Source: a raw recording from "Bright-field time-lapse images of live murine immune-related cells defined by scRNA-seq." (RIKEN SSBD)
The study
The depositors filmed single live mouse cells, then isolated each with an automated cell picker and profiled it by single-cell RNA sequencing, which gave its type. One set covers three cell lines (T cell, leukemia, hematopoietic progenitor); the other covers primary blood CD4+ T, CD8+ T and B cells.

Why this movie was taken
It is one of many recordings in a collection linking label-free images of single cells to their sequenced type; it was not chosen for any event. This cell was typed as the T cell line; the three lines were probably imaged as a mixture (inferred from the file name). Greyscale bright field, Nikon Ti2-E, 20x objective, one focal plane; there is no fluorescent marker, and brightness is optical contrast that depends on focus. 30 frames, 1 min apart, 0 to 29 min. The field is 32 x 32 µm, enlarged 4x from 100 x 100 pixels (0.08 µm per pixel as shown), so fine detail is limited. The crop appears to be re-centred on the cell in each frame, so travel cannot be read. Contrast is fixed; no frames were dropped or averaged. No treatment or control is recorded; medium, temperature and substrate are unknown.

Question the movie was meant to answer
What do the outline, size and internal texture of this live cell look like over half an hour, and do they change?

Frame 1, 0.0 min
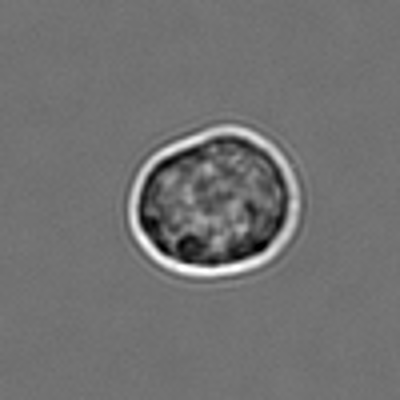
This T-cell-line cell is alive-looking, rounded and unpolarised: a continuous plasma membrane encloses a body roughly 12-13 µm wide and slightly shorter across, large for a resting mouse T cell but ordinary for a cycling line. In lymphocytes, an actomyosin cortex beneath the membrane pulls a weakly attached cell toward a sphere, while local actin growth or cortical weakening pushes out ruffles, blebs or a leading edge. Here one side is slightly flattened beside a blunt shoulder, so cortical tension is probably a little uneven, but the cell has no lamellipodium, uropod or bleb.

The nucleus normally fills most of a lymphoid cell, leaving a thin cytoplasm with mitochondria, vesicles and lipid droplets. Contrast comes from refractive index and focus, so the mottled interior probably mixes chromatin with organelles above and below it, and no nuclear border can be traced. Dense patches gather along one margin, including a round body about 2 µm across that could be a vacuole, droplet or organelle cluster. The sharp, unbroken rim argues against lysis or advanced apoptosis.

The movie tests, without stimulus, how steady this outline, size and texture stay over half an hour, as a label-free portrait to pair with the cell's transcriptome.

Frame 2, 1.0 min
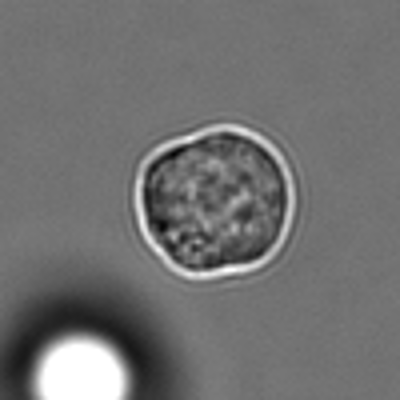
The T cell's cortex is remodelling within a minute: the outline has become rounder but slightly scalloped, roughly 1 µm narrower along its former long axis and barely taller. The shoulder has deepened into a shallow notch, and new flattened or dented stretches flank a blunt bulge on the side where the dense patches lay. Cortical actin generally turns over in tens of seconds, so uneven actomyosin tension probably lets some patches sink while neighbours bulge; a rolling cell showing another profile could look similar. Nothing protrudes far enough to be a bleb or leading edge.

The round body has given way to a cluster of small granules, favouring grouped organelles over one vacuole or droplet, though the thinner rim suggests that focus also shifted.

A strongly defocused round object, probably a floating cell or particle at another height, now lies nearby. The T cell does not visibly touch it, so the denting cannot be called a contact response.

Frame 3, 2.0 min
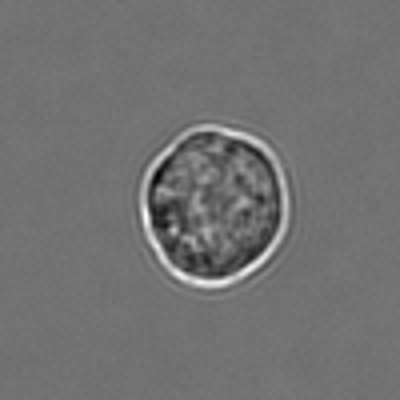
The T cell is redistributing its volume rather than growing or shrinking: it has narrowed by about 1 µm and lengthened by roughly half that along the other axis, leaving its projected area nearly the same. The dent beside the blunt bulge has filled into a smooth, rounded end. The shoulder notch persists a micrometre or two farther along the margin, and a faint new dip lies across from it. Such short-lived dents probably reflect local actomyosin contraction and relaxation, with cytoplasm pushed elsewhere at roughly constant volume.

Several central patches keep nearly the same arrangement while the notch shifts, so cortical deformation now looks likelier than the whole cell rolling. The marginal granules stay together but rearrange, as organelles jostled in a deforming cytoplasm would; a small focus change could add to this.

The defocused neighbour is gone, which fits an unattached object, although re-centring hides which of the two moved. The flank that faced it remains flattened, further weakening a contact explanation.

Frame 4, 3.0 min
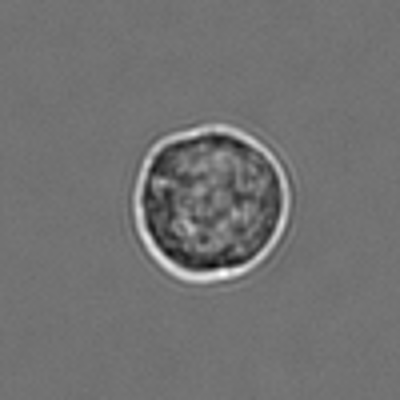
The T cell is relaxing back toward a sphere: it has widened by roughly half a micrometre and shortened slightly less, so its projected area barely changes. This again fits cytoplasm being redistributed by cortical tension rather than swelling or water loss. The flank that held the shoulder notch has bulged out, leaving a shallower dip about 2 µm back along the margin, close to where the notch lay at 1.0 min. The opposite shoulder has flattened, and a small new dent marks the rounded end.

The dip therefore went one way and came back, as contraction recurring at a favoured place would make it do, rather than spreading steadily round the cortex. A cell rocking slightly on the substrate would also carry a dip back and forth, and some bright material near the granular margin may shift the same way round, so my earlier preference for deformation over rolling was too firm.

The dense patches beside that margin are less distinct, and much of the interior cannot be matched between frames. Organelle movement, rolling or a focus change could each explain this. The rim is intact, with no bleb or leading edge.

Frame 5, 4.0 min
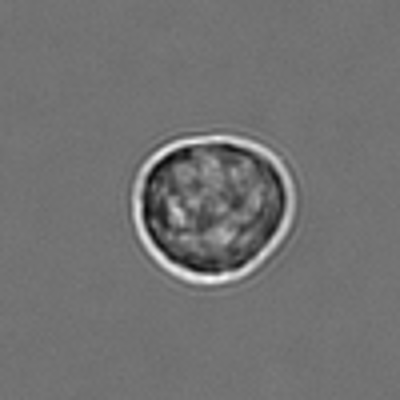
The T cell has passed through the near-spherical shape and flattened the other way, so my 3.0 min reading of simple relaxation toward a sphere was incomplete. It is roughly 0.6 µm wider and 0.7 µm shorter, with almost the same projected area, and is again wider than tall, as at the start. Cortical tension therefore seems to be shifting around the cell while cytoplasm is displaced at near-constant volume. In mouse blastomeres, cortical contraction waves recur every 80-150 s (PMC8982894), but one reversal sampled each minute cannot establish an oscillation here.

The dip beside the blunt end has largely smoothed out, while the flank next to the opposite dent has straightened, leaving a rounded corner. These dents last only a minute or two, as local contractions would.

The internal texture looks coarser, but much of its pattern keeps its arrangement from the previous minute, with almost no turning. The contents thus stayed in place while the outline changed, which favours true deformation over a slightly non-spherical cell tumbling. The thicker rim suggests a focus or height change, so the coarsening itself need not mean organelle rearrangement. The cell remains intact and has no leading edge.

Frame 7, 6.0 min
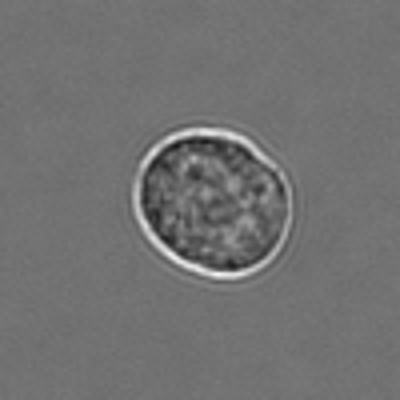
The T cell first bulges out and is then indented again, so its cortex keeps remodelling without settling into a polarised shape. By 5.0 min the straightened flank beside the rounded corner has filled out, leaving a smooth oval. By 6.0 min a new shallow notch has formed at one shoulder and the opposite flank has straightened, so the cell is longer obliquely at nearly the same projected area. Cortical contraction on these two sides would displace cytoplasm along the perpendicular axis.

From 5.0 min the bulged sector has a thinner rim and, at first, a paler interior than the opposite, dark-bordered side. The notch appears where this sector meets the thicker rim. A locally weakened cortex pushed out by internal pressure, perhaps an early, very broad bleb, could explain this, with the notch marking its stiffer edge. A tilted cell whose sides lie at different heights would look much the same, and no distinct bleb neck or leading edge is visible.

The internal patches cannot be matched from minute to minute, so they favour neither deformation nor rolling.

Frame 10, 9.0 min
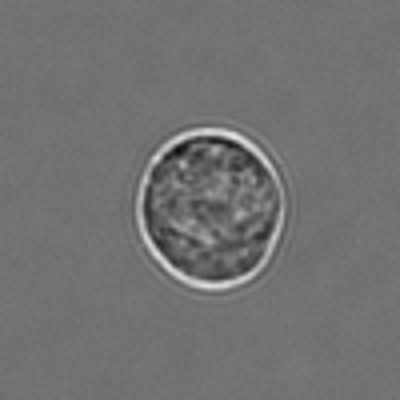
The T cell appears to be turning in place while it keeps deforming without polarising. From 6.0 to 9.0 min its internal texture lines up best when turned roughly 20-40° each minute, always the same way round, and the small dense granules beside one flank at 7.0 and 8.0 min move along the margin in that direction. A loosely held cell rotating on the substrate would carry all of this together; cytoplasm circulating inside a stationary cortex is possible but less simple. The total is perhaps a quarter turn, with the last minute least certain.

The outline does not simply turn with the contents, so the cortex is also remodelling. The shoulder notch refills into a smooth oval by 7.0 min, several straight stretches meet at blunt corners by 8.0 min, and by 9.0 min the cell is about 1 µm longer than wide, with one flank slightly dented toward the far end. Projected area varies by only about 5%, so shifting cortical tension explains this better than swelling. The earlier bulge did not grow, which weakens my early-bleb suggestion.

At 9.0 min a dark, curved band crosses the cell near that dent, setting off a finer-textured, blunt cap. It could be the nuclear margin beside a pocket of cytoplasm, or cortex left behind a new, broad bleb; rotation or focus may have brought it into view.

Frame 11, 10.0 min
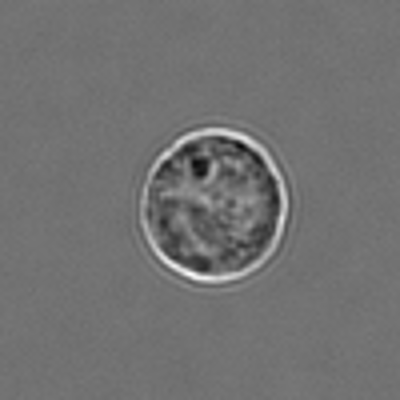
The T cell rounds up again: it shortens by roughly half a micrometre along its long axis while its width hardly changes. The dent beside the blunt cap has filled and the curved band is gone. A broad bleb regaining its cortex and retracting could do this, but so could relaxation of a local contraction, or rolling that took the band out of focus. The slightly smaller projected area is too close to edge and focus uncertainty to show volume loss. A new shallow notch marks the shoulder at the other end, so cortical remodelling continues.

Inside that shoulder, a sharply defined dense body about 1.5 µm across, with a bright crescent on one side, is now conspicuous. It lies close to where the turning cell had carried the marginal granules, so it is probably part of that group, drawn together or brought into focus, rather than a fresh macropinosome. Contrast alone cannot tell a vacuole or lipid droplet from clustered organelles. The rest of the interior cannot be matched to the previous minute, so whether the cell is still turning is unclear.

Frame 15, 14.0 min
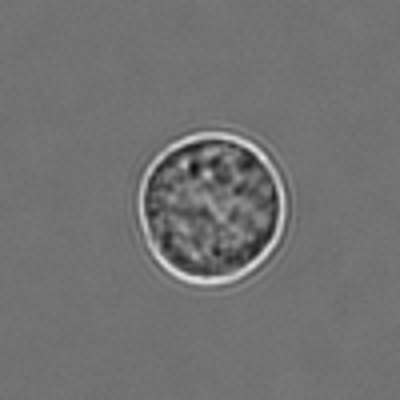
The T cell pushes out one flank and draws it back, ending smoothly rounded. At 11.0 min the notch has shallowed and a side has flattened; by 12.0 min the cell is about half a micrometre wider and slightly shorter. The bulging flank contains a pale, thin-rimmed crescent, about 1 µm deep, outside the darker interior, and both vanish by 13.0 min. In other cells, a shallow bleb looks like this when membrane lifts off the cortex, fills with fresh cytosol, then retracts over 1-2 min as cortex reforms (PMC4632591). My blebbing suggestion therefore regains some support, although a tilted or defocused edge remains possible.

The dense body stays within about 2 µm of its place in the same sector but appears compact, divided, compact and then small again. It is more likely a shifting organelle cluster than a single vacuole or droplet, though focus contributes. The surrounding texture also keeps its orientation to within about 10° each minute, so the earlier turning has largely stopped.

Small losses have added up: at 11.0 min the projected area is about 15% below its starting value, and it recovers only slightly. Rounding into greater height or a change of focus could do this, so it is not evidence of water loss.

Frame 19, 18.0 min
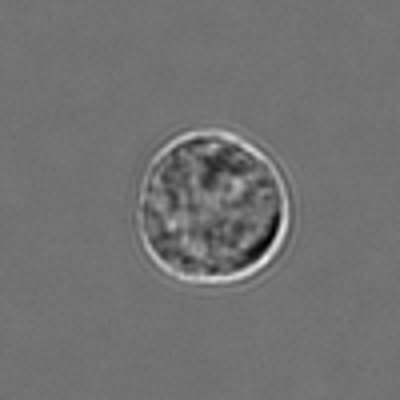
The T cell makes another shallow bulge, then pulls back into an angular shape. By 15.0 min a pale, thin-rimmed crescent pushes out at the end opposite the dense cluster, outside a boundary where the granular interior stops. This repeats the 12.0 min event on a different part of the margin and strengthens the blebbing reading: cytosol probably fills membrane lifted from the cortex. By 16.0 min the crescent has gone and straight stretches meet at blunt corners, as uneven cortical tension would produce. A shallow dent on a neighbouring flank is clear at 17.0 min and filled by 18.0 min.

Where that dent was, a dark crescent nearly 5 µm long now lies just inside the rim. It may mark the old cortex or dense cytoplasm behind refilled membrane, but the thin opposite rim makes tilt or edge optics equally plausible.

The dense cluster stays in its sector through 16.0 min, then cannot be followed confidently. Overall size at 18.0 min matches 14.0 min, with no lasting polarity.

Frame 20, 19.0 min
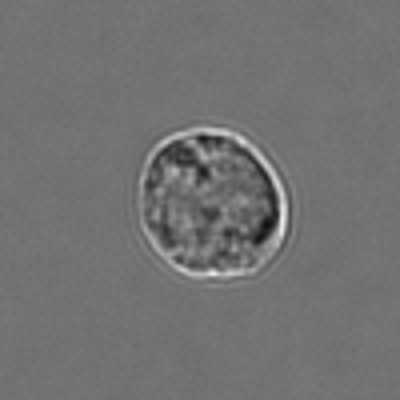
The T cell's cortex is pulling unevenly again, and a new organelle-poor pocket has opened at its margin. Two opposite flanks straighten, and the margin beside the pocket flattens into a blunt corner, leaving a cell of almost the same size. The dark crescent that lay against the membrane at 18.0 min now partly separates from it. Between them lies a pale, thin-rimmed pocket roughly 1 µm deep and 4 µm long.

The dark band therefore more likely marks a real boundary, perhaps cortex or dense cytoplasm, than the edge optics I left open. Membrane detaching from the cortex could let cytosol fill the gap, a third example of the shallow-bleb pattern. However, the outer membrane scarcely advances and is flat over the pocket, so inward contraction of the granular cytoplasm fits as well as pressure-driven bulging.

The dark band and some dense patches across the cell seem displaced the same way round, so slight rolling or tilt may contribute. No leading edge forms.

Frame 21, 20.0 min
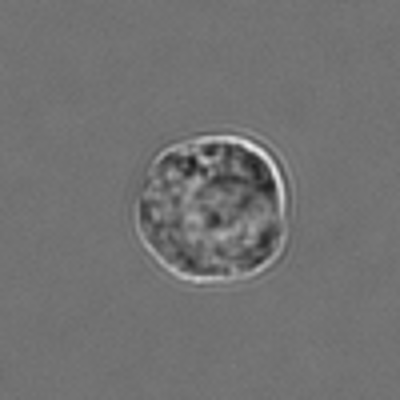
The T cell's organelle-poor pocket closes within a minute as its margin rounds out and granular, dense material reaches the membrane there. A shallow bleb whose cortex is rebuilt would end this way, and so would relaxation of an inward contraction of the granular cytoplasm. The membrane has not visibly been drawn inward, so retraction of a bulge is not what closed it.

A small notch now dents the flank where the pocket began, and a faint dip marks the opposite shoulder. Uneven cortical tension has probably moved again: the cell is about 0.3-0.5 µm shorter and scarcely wider, with nearly unchanged area.

The dark band has broken into separate patches, which favours dense cytoplasm or organelles over a continuous old cortex. A dark spot near the cell's centre, perhaps a nucleolus, stays almost in place, arguing against extensive rolling. A thin dark arc appears beyond it, possibly part of the nuclear margin, though a focus change could have revealed it.

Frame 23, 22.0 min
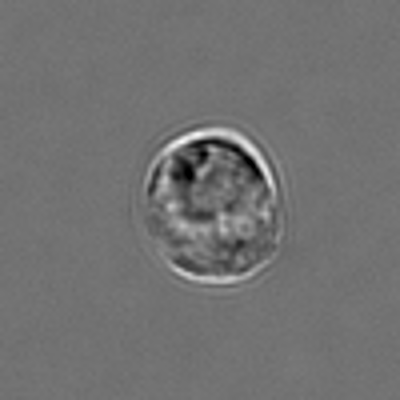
The T cell is being squeezed along one axis and lengthened along the other: it narrows by about 1 µm over the two minutes and lengthens by roughly 0.7 µm, nearly all of it in the first. Contraction of the cortex along both flanks would push cytoplasm toward the ends like this. Once lengthening slows, the continued narrowing lowers the projected area by perhaps 5%, so some cytoplasm has probably moved out of the plane. The pocket's notch and the opposite dip are gone, leaving a smooth dome and a blunter far end with one slight corner, but no leading edge or uropod.

The dense cluster near the domed end fuses into one very dark body about 2 µm long at 21.0 min, then partly separates again. It stays in its sector, supporting a mobile organelle group, although the deepening dark crescent and thickening rim there, with a fainter rim along the lower flanks, suggest tilt or height change adds contrast.

By 22.0 min a curved dark edge partly encloses a fine-textured region about 4 µm across. It may be a nuclear lobe, but the 20.0 min arc cannot be matched to it, so my nuclear-margin suggestion remains unconfirmed.

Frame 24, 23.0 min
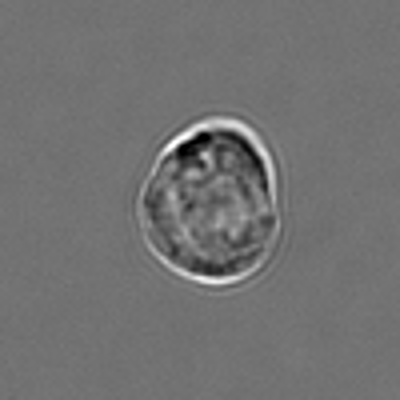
The T cell is pushing cytoplasm into its domed end, giving the clearest front-to-back asymmetry so far. It lengthens by about 1 µm without further narrowing and becomes egg-shaped. One flank beside the dome flattens, and a shallow dip marks the other farther down, while the opposite end stays broad. Contraction around these shoulders, or a softer cortex at the dome, could drive this. Early polarisation is possible, but the smooth tip has no lamellipodium, and similar shapes have been brief. The projected area looks slightly larger, which could reflect flattening or tilt rather than swelling.

The dense cluster has become one very dark body, nearly 3 µm long, against the membrane at the flattened flank. Organelles may have been carried outward with the cytoplasm, although the thick rim there suggests that height adds contrast.

The curved edge from 22.0 min is gone, and a fine-textured region now occupies the cell's centre. It may be the nucleus, but it cannot be matched to the earlier suspected lobe.

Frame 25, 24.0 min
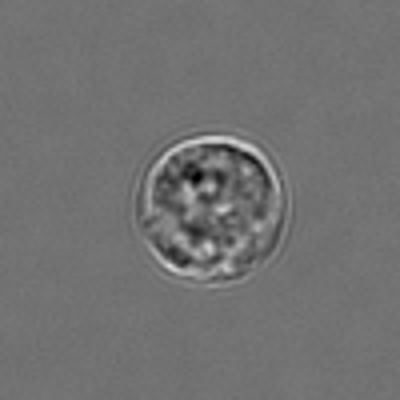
The T cell withdraws its dome and rounds up within a minute, so the possible early polarisation at 23.0 min was not sustained. It shortens by roughly 1.5 µm and widens by about half a micrometre, leaving a nearly circular outline, while the flattened flank and the dip opposite both fill. Cortical tension evening out around the cell would produce this. The projected area falls by about 7%, more than in most earlier changes. Because a rounding cell gains height, this is probably cytoplasm moving out of the plane rather than volume loss, though an elongated cell tipping toward upright would look similar.

The very dark body is now a smaller, compact granule group 2-3 µm inside the membrane, as if carried back with the dome's cytoplasm; a focus change may add to its shrinkage. Coarse mottling replaces the fine-textured centre, so that region cannot be confirmed as the nucleus.

At the far end, a thin-rimmed, pale margin lies outside the granular interior on one side, possibly another shallow bleb, but its blurred double edge could equally reflect tilt.

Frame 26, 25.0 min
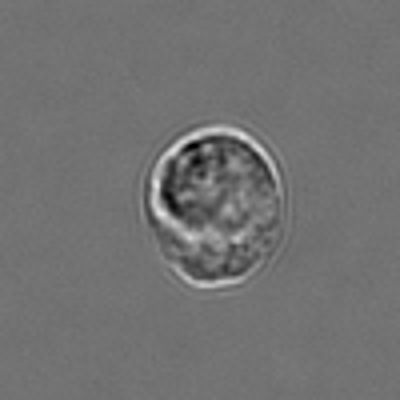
The T cell is elongating again, now with the end opposite the earlier dome set apart as a distinct cap. It lengthens by about 1 µm and narrows by roughly half that, becoming egg-shaped at little-changed projected area, so cytoplasm is probably being redistributed once more.

A bright ridge leaves the membrane at one shoulder and runs inward, incompletely separating the larger body from a granular cap 3-4 µm deep. The cap includes the side where a pale margin lay at 24.0 min, so a broad bleb there may have enlarged, leaving old cortex behind. However, its granular content does not fit a fresh, organelle-poor bleb. Contraction around the shoulders, pressing cytoplasm toward this end, explains it as well, and so would a nuclear edge or two parts of the cell lying at different heights. Nothing indicates division: the boundary is one-sided, without a matching furrow opposite.

The compact dense group has broken into smaller granules in the same sector, while new dark crescents line the thickened rim nearby, where tilt or height probably adds contrast.

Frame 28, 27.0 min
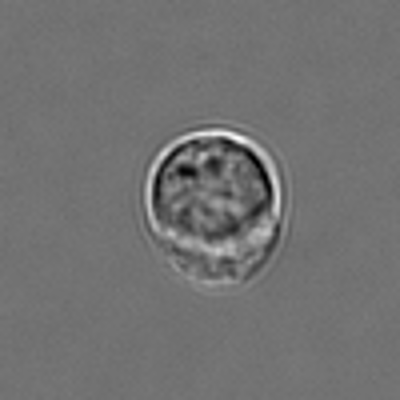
The T cell holds its two-part shape for two more minutes, making the cap its most persistent asymmetry so far. By 26.0 min the cap has pushed out about 0.5 µm and rounded, reaching about 4 µm deep. By 27.0 min its tip has drawn back by roughly 1 µm, while the larger body has widened slightly into a near-circle. The boundary also creeps toward the tip by about half a micrometre each minute, so by 27.0 min the cap, now about 2.6 µm deep, has been shortened from both sides.

The incomplete ridge of 25.0 min now spans the cell, so calling it one-sided no longer holds. A dark-lined margin behind a broad bleb would look like this, with granules having flowed in and cortex perhaps rebuilding to retract it. A contractile shoulder or nuclear edge remains possible, and the cap's fainter rim suggests it lies at another height. A notch beside a small granule-bearing bulge at 26.0 min is gone a minute later, so it was not a developing division furrow.

The dense granules gather, then separate into two bodies in the same sector, arguing against extensive rolling.

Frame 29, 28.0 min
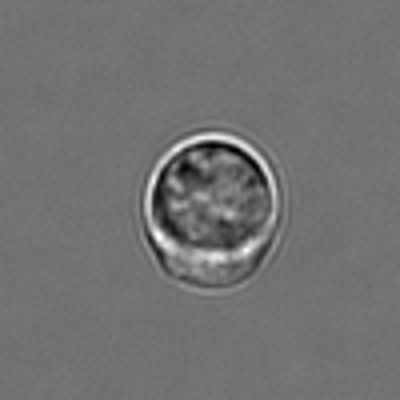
The T cell has sharpened into a two-part form: a near-spherical granular body carrying a smooth, symmetrical cap, now in its fourth minute. The boundary, which had been creeping toward the tip, hardly moves over this minute, while the cap's tip pushes back out by a few tenths of a micrometre. The cap therefore holds at about 3 µm deep rather than being withdrawn.

The ridge has become an even arc that merges with the body's rim on both sides. The cap is paler and finer-textured, as if its granules had left it or gone out of focus. This fits organelle-poor cytosol outside a cortex-like boundary better than a nuclear edge. Blebs in other cells usually retract over 1-2 min (PMC4632591), so this is not an ordinary transient bleb; a stabilised bleb or a thin lamella is possible. The cap's weak, dark-lined margin suggests it lies at another height, and in another cell of this line a pale, dark-edged margin recurs over several minutes without a bulge, so contrast alone cannot identify a bleb. Its straight flanks taper without a furrow, arguing against division.

The two dense bodies have merged into one irregular patch in the same sector, again arguing against extensive rolling.

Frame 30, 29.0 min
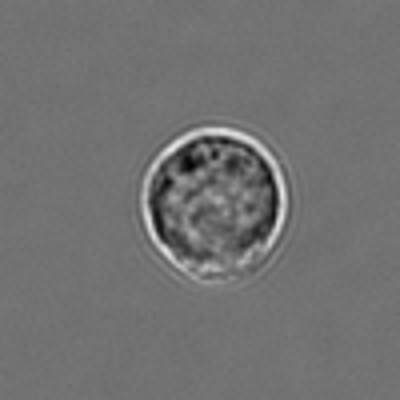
The T cell is merging its cap back into the main body, ending the two-part form after about four minutes. Overall length falls by only about 0.3 µm, to roughly 12 µm, but the granular body advances by about 1.5 µm into the cap, which shrinks to a pale, tapered remnant about 1 µm deep. The cap therefore fills more than it retracts. The even boundary breaks into bright patches, as expected if old cortex disassembled and granular cytoplasm flowed through, while a relaxing shoulder would let the body widen by about 1 µm. A cap coming into the body's plane by tilt would look similar. Projected area hardly changes, so nothing suggests swelling.

The irregular dense patch is now a compact body with several smaller granules in the same sector, again arguing against extensive rolling.

Over half an hour the cell keeps an intact rim while its outline and texture change almost every minute. It ends more than a tenth smaller in projection than it began, with most of that difference already present by 11.0 min, so the closing shape changes did not cause it. Restless cortical remodelling probably drives the shape changes, without sustained polarity or division.

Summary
This rounded T-line cell kept an intact membrane rim and changed shape almost every minute. Lymphocytes balance internal pressure against a contractile actomyosin cortex, so shifting tension probably dented some regions and displaced cytoplasm into others. From 0 to 10 min, shallow dents appeared and filled within a minute or two. At 3-4 min the outline changed while the texture stayed in place, so this was true deformation, but between 6 and 9 min the contents also turned by perhaps a quarter turn, as in a loosely held cell rotating in place. Pale, organelle-poor margins then appeared at 12, 15 and 19 min, each gone a minute later, as shallow blebs might be. At 19 min, however, the outer membrane scarcely advanced, so inward contraction fits as well. The cell narrowed and lengthened from 20 to 23 min, then rounded at 24 min. A cap at the end opposite the earlier dome lasted from 25 to 28 min and was being absorbed at 29 min. No lasting leading edge, uropod or division furrow formed. Only one plane was imaged and neither cortex nor membrane was labelled, so tilt and focus could contribute throughout.

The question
The movie answers clearly for outline, but only partly for size and texture. The outline goes from a broad oval (0 min) to notched (6 min), most nearly circular (11 and 14 min), egg-shaped (23 min), capped (25-28 min) and tapered (29 min). Projected size stays around 12 µm across, but it is not steady: the area falls by about 15% over the first 11 min, then fluctuates and ends near that lower level. Rounding into greater height or a focus change could explain this, so volume loss is not shown. Texture remains granular. Its pattern can be followed across some minutes (3-4, 6-9, 10-14 and much of 20-28 min) but is lost in others, where focus, rotation and organelle movement cannot be separated. The nucleus was never securely identified. Two other T-line cells and a progenitor-line cell from the collection changed outline at a similar rate, so the restlessness is not peculiar to this cell or clearly to its type.

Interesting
1. A cap with a cortex-like inner boundary persisted for about four minutes. It was shortened from both sides by 27 min, held at 28 min, then filled more than it retracted. It could be a stabilised bleb whose old cortex disassembled, but confidence is low. Ordinary blebs retract in 1-2 min (PMC4632591), mouse cytotoxic T cells blebbed only after Arp3 knock-down in one study (PMC7028084), and tilt or a nuclear edge could mimic it. Another T-line cell showed a recurring pale, dark-edged margin without a bulge. Fast 3D imaging of membrane, F-actin, myosin and nucleus would tell.

2. A dense granule group, probably carried along the margin as the contents turned at 7-9 min, then stayed in one sector whenever it could be seen. It lay opposite the pale margin at 15 min and the cap at 25-29 min. This could be a weak polarity axis, with organelles grouped away from softer cortex. Confidence is low because the cluster was not followed continuously. Labelling centrosome, mitochondria, lysosomes and lipid droplets across many cells would test it.

3. Dents came and went without visible contact or known stimulus, one returning to nearly the same place (1-3 min). They could reflect spontaneous contractility, like the cortical waves that recur every 80-150 s in mouse blastomeres (PMC8982894), but one frame per minute cannot resolve such a rhythm. I am confident of the shape changes, but not of their cause. Myosin or ROCK inhibition, filmed every few seconds beside untreated cells and with temperature and medium controlled, should reduce them if contractility drives them.

